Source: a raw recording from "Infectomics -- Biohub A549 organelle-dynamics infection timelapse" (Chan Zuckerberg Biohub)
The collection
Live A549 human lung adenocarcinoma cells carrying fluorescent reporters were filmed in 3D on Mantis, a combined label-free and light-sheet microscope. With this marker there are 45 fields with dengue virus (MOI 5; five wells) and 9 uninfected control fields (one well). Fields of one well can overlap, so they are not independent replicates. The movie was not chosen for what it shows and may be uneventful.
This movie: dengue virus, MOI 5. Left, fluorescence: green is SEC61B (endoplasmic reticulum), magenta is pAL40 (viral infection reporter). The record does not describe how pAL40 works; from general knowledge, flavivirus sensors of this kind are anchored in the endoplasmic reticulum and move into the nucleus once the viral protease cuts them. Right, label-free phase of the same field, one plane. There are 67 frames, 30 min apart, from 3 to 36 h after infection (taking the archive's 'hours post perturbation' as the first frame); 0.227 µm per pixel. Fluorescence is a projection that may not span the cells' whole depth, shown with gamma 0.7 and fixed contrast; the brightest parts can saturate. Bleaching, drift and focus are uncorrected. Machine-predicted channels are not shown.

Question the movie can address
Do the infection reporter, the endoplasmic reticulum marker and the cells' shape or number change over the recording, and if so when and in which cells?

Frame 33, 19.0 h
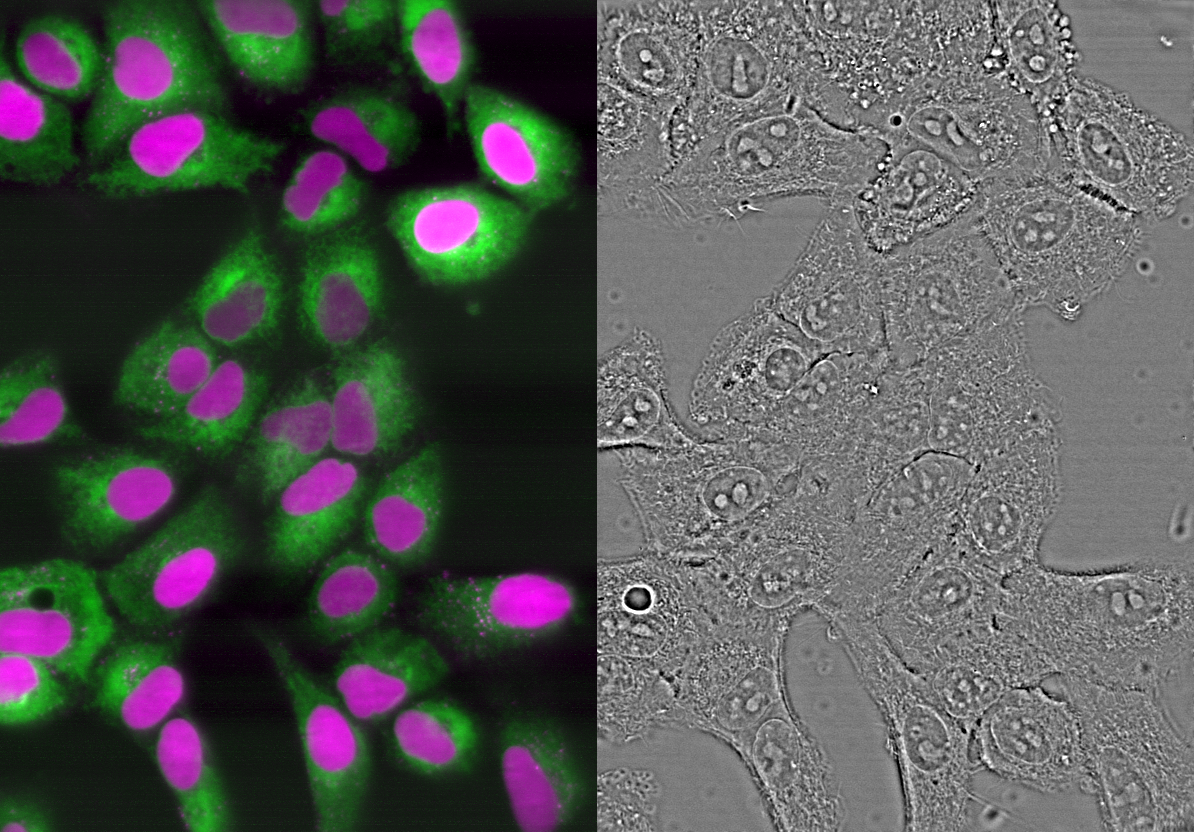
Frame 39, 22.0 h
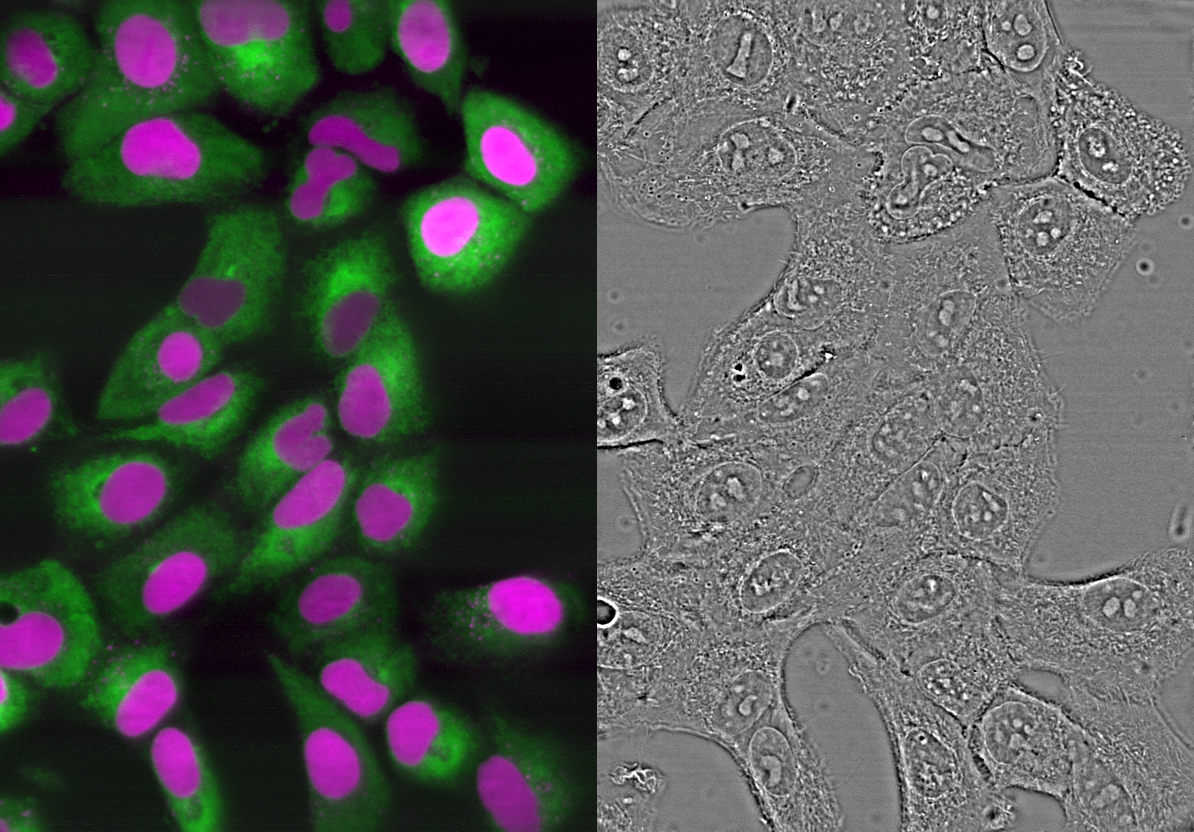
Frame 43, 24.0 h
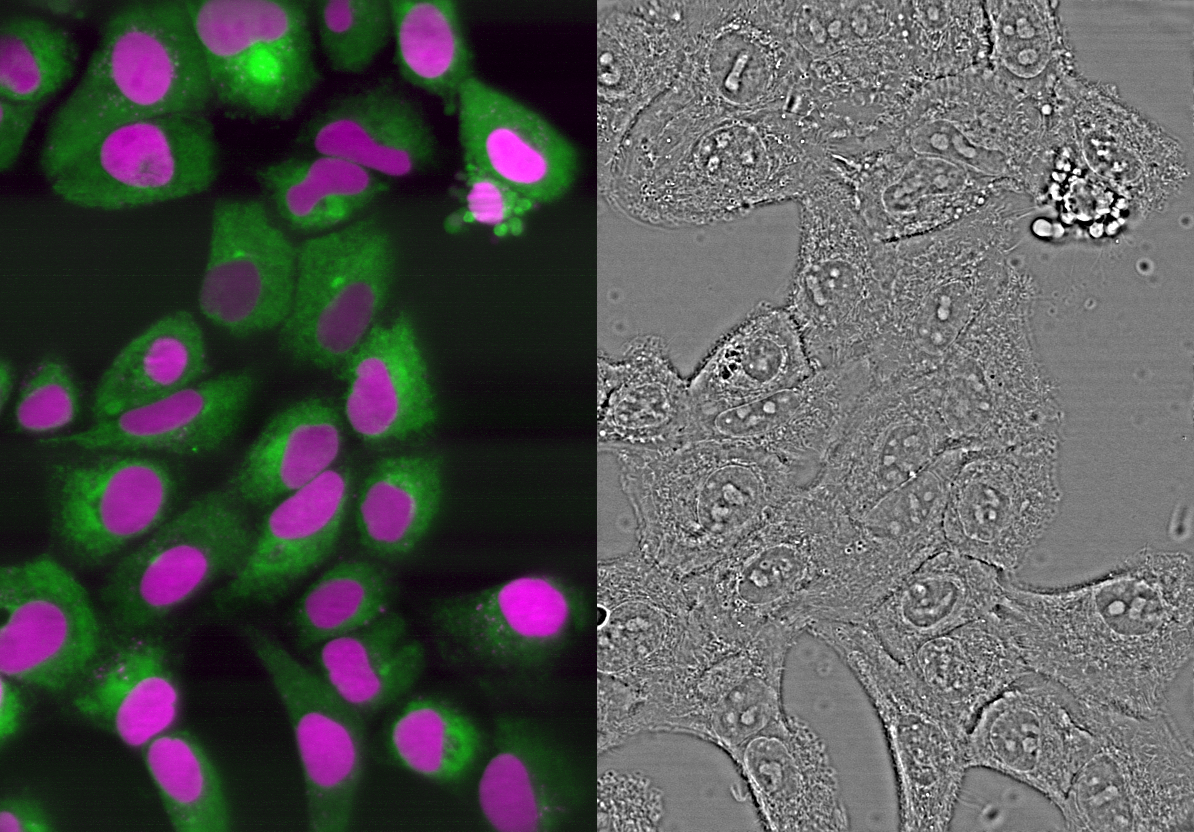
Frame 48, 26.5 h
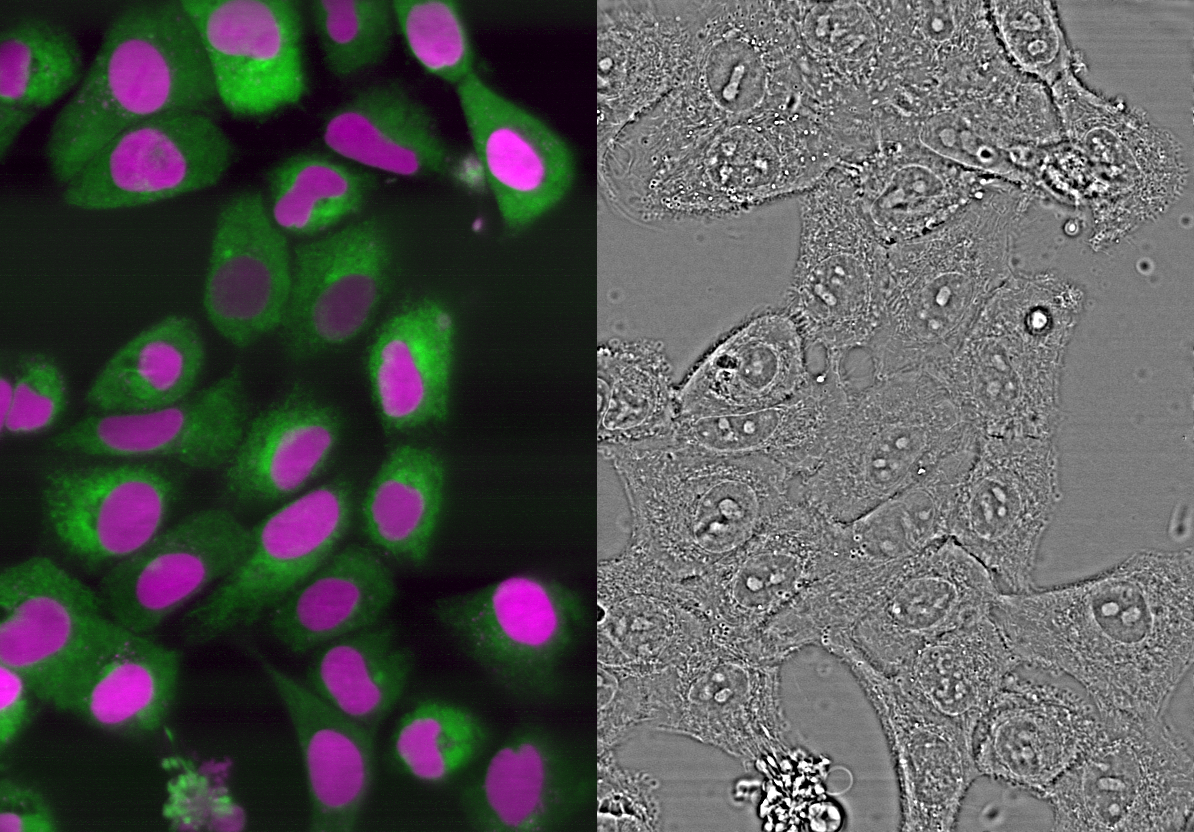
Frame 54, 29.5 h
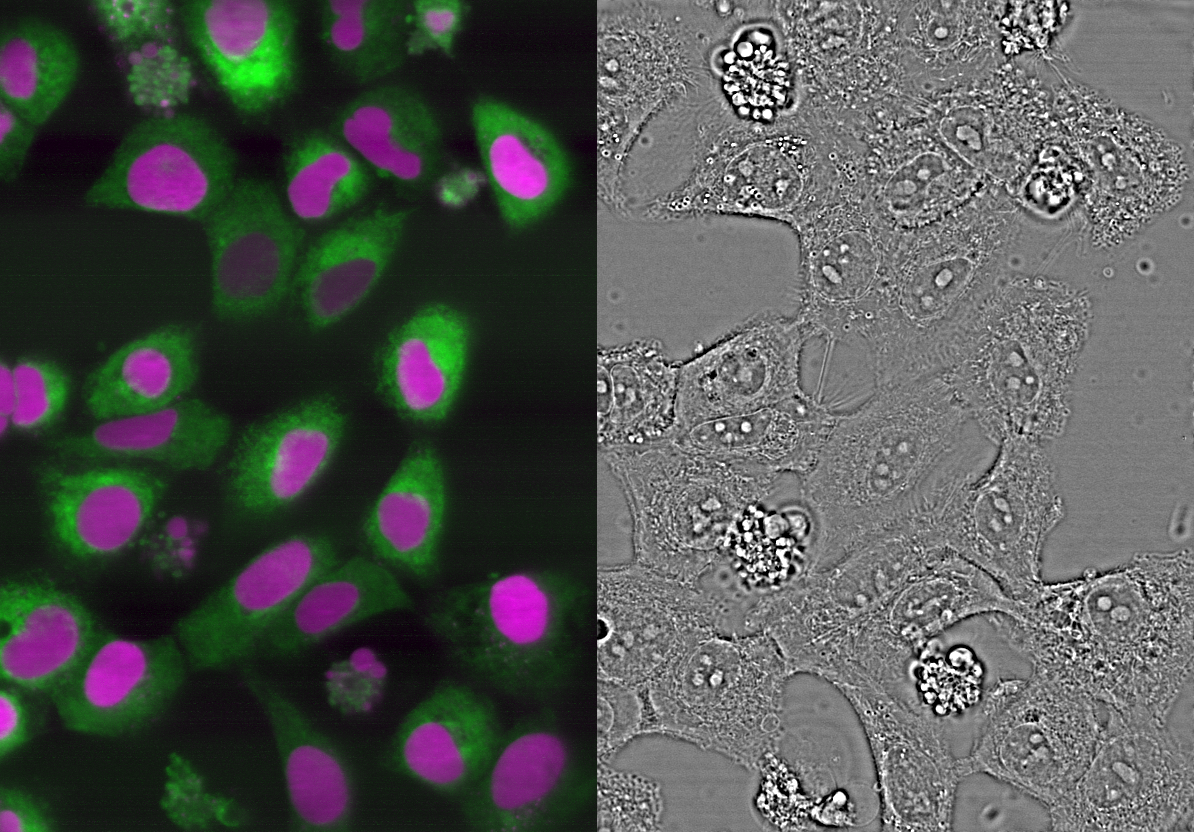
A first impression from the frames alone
Lasting kidney-shaped nuclei curve around a juxtanuclear SEC61B-rich region. Seen: the lower partner's nucleus is bent by 19 h. It stays concave after the two nuclei separate at about 25.5 h, and SEC61B is concentrated in the concavity. By 33-36 h that ER surrounds a darker spot. The right daughter of the dim-nucleus mother also has bright ER against an indented nuclear face from about 26 h. The shape outlasts nuclear contact, so crowding alone is a weak explanation. Known: flaviviruses reorganise perinuclear ER and cytoskeleton, and nuclear indentation has been reported in infected cells. Inference: this may be a replication compartment pressing on the nucleus. A centrosome-Golgi region could look the same.

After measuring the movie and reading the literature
Bean-shaped nuclei beside dense ER in dengue
One pair of sister cells in this dengue-exposed field has bent nuclei, the lower one curving around dense endoplasmic reticulum, but uninfected cells had bent nuclei about as often (16 of 86 against 13 of 91), and bean-shaped nuclei beside a virus-built ER compartment are already published.

Whether a virus compartment bends these nuclei cannot be tested: nothing viral, centrosomal or Golgi is labelled. The two tests available did not support it. In shuffled green-only crops, concave nuclei numbered 13 of 91 in three infected fields and 16 of 86 in three control fields (p 0.54). ER in their hollows was not significantly denser in infected cells (median ratio 1.00 against 0.93, p 0.35; above 1.3 in 2 of 13 against 0 of 16).

What is seen. A mother cell divides at about 13.5-14 h. The lower daughter's nucleus is nearly convex until 18.5 h, bends by 19.5 h (solidity 0.88), stays concave after the nuclei separate, and eases to 0.91-0.94 by 36 h. Its hollow holds 1.3-1.9 times the perinuclear ER level at 24-31 h, but only 0.9-1.3 times afterwards. The upper daughter bends, relaxes at 25-28 h and bends again. A bright disc with a dark core is visible from about 17 h, before the clear bend and much earlier than the first reader noted. Phase shows the same bent outlines, so projection did not create them; it could still exaggerate the ER enrichment. The third cell named fails: its nucleus is convex (0.96-0.98), although its ER is one-sided.

Control cells bend too. Newly divided uninfected cells carry nuclei indented beside an ER- and reporter-rich spot, and a second control field shows more. That this spot is the centrosome-Golgi region is inference. Persistence in controls was viewed, not measured.

One measure does differ. ER round convex nuclei is more one-sided in infected fields at 5 of 7 times (19 h: 1.81 against 1.40). The gap comes mostly from wells B4 and B2; in this movie it vanishes by 31.5 h. With one control well this is descriptive, and it does not bear on nuclear shape.

The nearest paper, PMC8699624, already describes a toroidal ER viroplasm organised around the centrosome, a nucleus typically distorted into a bean shape beside it in Zika infection, and similar toroidal viroplasms in dengue infection. PMC13517270 and PMC10754076 support the compartment. The rivals overlap, because the published compartment is built at the centrosome.

My reading, inferred: an ordinary A549 nuclear indentation, with perhaps some viral thickening of ER in this pair. All that is left as new is the order of events in one pair, without markers. The archive has no paper.

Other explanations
A. Virus compartment pressing on the nucleus (first reader). For: published bean nuclei beside a toroidal viroplasm, and dengue forms such viroplasms; disc with dark core precedes the clear bend in this pair; pocket enrichment 2/13 infected vs 0/16 control. Against: equal concave frequency; pocket ER not different overall; strongly one-sided ER with a convex nucleus in the right daughter; bend and pocket ER both ease while infection continues. About 0.2 as the necessary cause.

B. Ordinary centrosome-Golgi-side indentation. For: checks. Against: near-convex interval at 14.5-18.5 h; no organelle label. About 0.5 as main cause; can coexist with A, since the published compartment forms at the centrosome.

C. Crowding or sister contact. For: deepest bends overlap contact at 20-24 h. Against: lower sister stays concave, and the upper bends again, after separation. About 0.2.

D. Artefact. The bent outline is also in single-plane phase and in green alone, so projection did not make it, and these two nuclei are not saturated. Projection could however produce or weaken apparent ER enrichment and the dark core by stacking thicker ER beside the nucleus. About 0.03 for shape, about 0.2 for the ER enrichment.

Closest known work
Nearest: PMC8699624 (opened at keyword passages). Zika makes a compact, mostly toroidal ER viroplasm beside the nucleus, 'the nucleus is typically distorted into a concave bean-like shape adjacent to the viroplasm', with centrosome and Golgi MTOC associated; dengue serotype 2 forms similar toroidal viroplasms, mature at 48 h. The passage cites Fig. 1 and Movie S1 (figures not viewed). Same: bean nucleus, adjacent dense ER, hollow core. Different: SNB19 cells, viral markers stained; the bean-shape sentence is about Zika. Left as new: only the single-pair timing, which is not established as viral.
PMC13517270 (opened at passages): toroidal Zika compartment with the centrosome in its core; NS3 alone makes a similar structure.
PMC10754076 (opened, first 12,000 characters): Zika and dengue concentrate ER in perinuclear main replication compartments; a keyword search including 'kidney', 'concave' and 'indent' returned no match, and it also returned none for words the paper does contain, such as DENV, so that absence is not informative.
PMC9640912 (opened at passages): live dengue ER-plus-protease reporter; perinuclear ER rises with infection. No nuclear shape in the passages read.
PMC10766649 (abstract only): SUN2 and flavivirus replication organelles.
PMC4350100 (abstract only): nuclear lobulation from abnormal telophase microtubules.

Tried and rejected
Automatic solidity comparison: its overlay outlines many gaps between cells as 'nuclei', so its fractions are not used. Replaced by shuffled green-only crops: one scorer who had already seen the movies; out-of-focus and very bright nuclei are missed, and the upper sister is not among the crops, so sensitivity is incomplete, though the lower sister was recovered at both times (crops 12, 84).
In concave automatic objects the brightest sector lay within 30° of the pocket in only 0.29-0.33 of infected and 0.18-0.25 of control objects (gaps included); in the hand-checked 29 it did so in 4 of 13 infected and 6 of 16 control, so bright ER generally does not sit in the hollow.
An earlier script failed on a library name. Control field_A_2_001000 is dim or defocused in part of frame 56. Persistence in controls was viewed but not tracked quantitatively. Well and infection are confounded for the control.

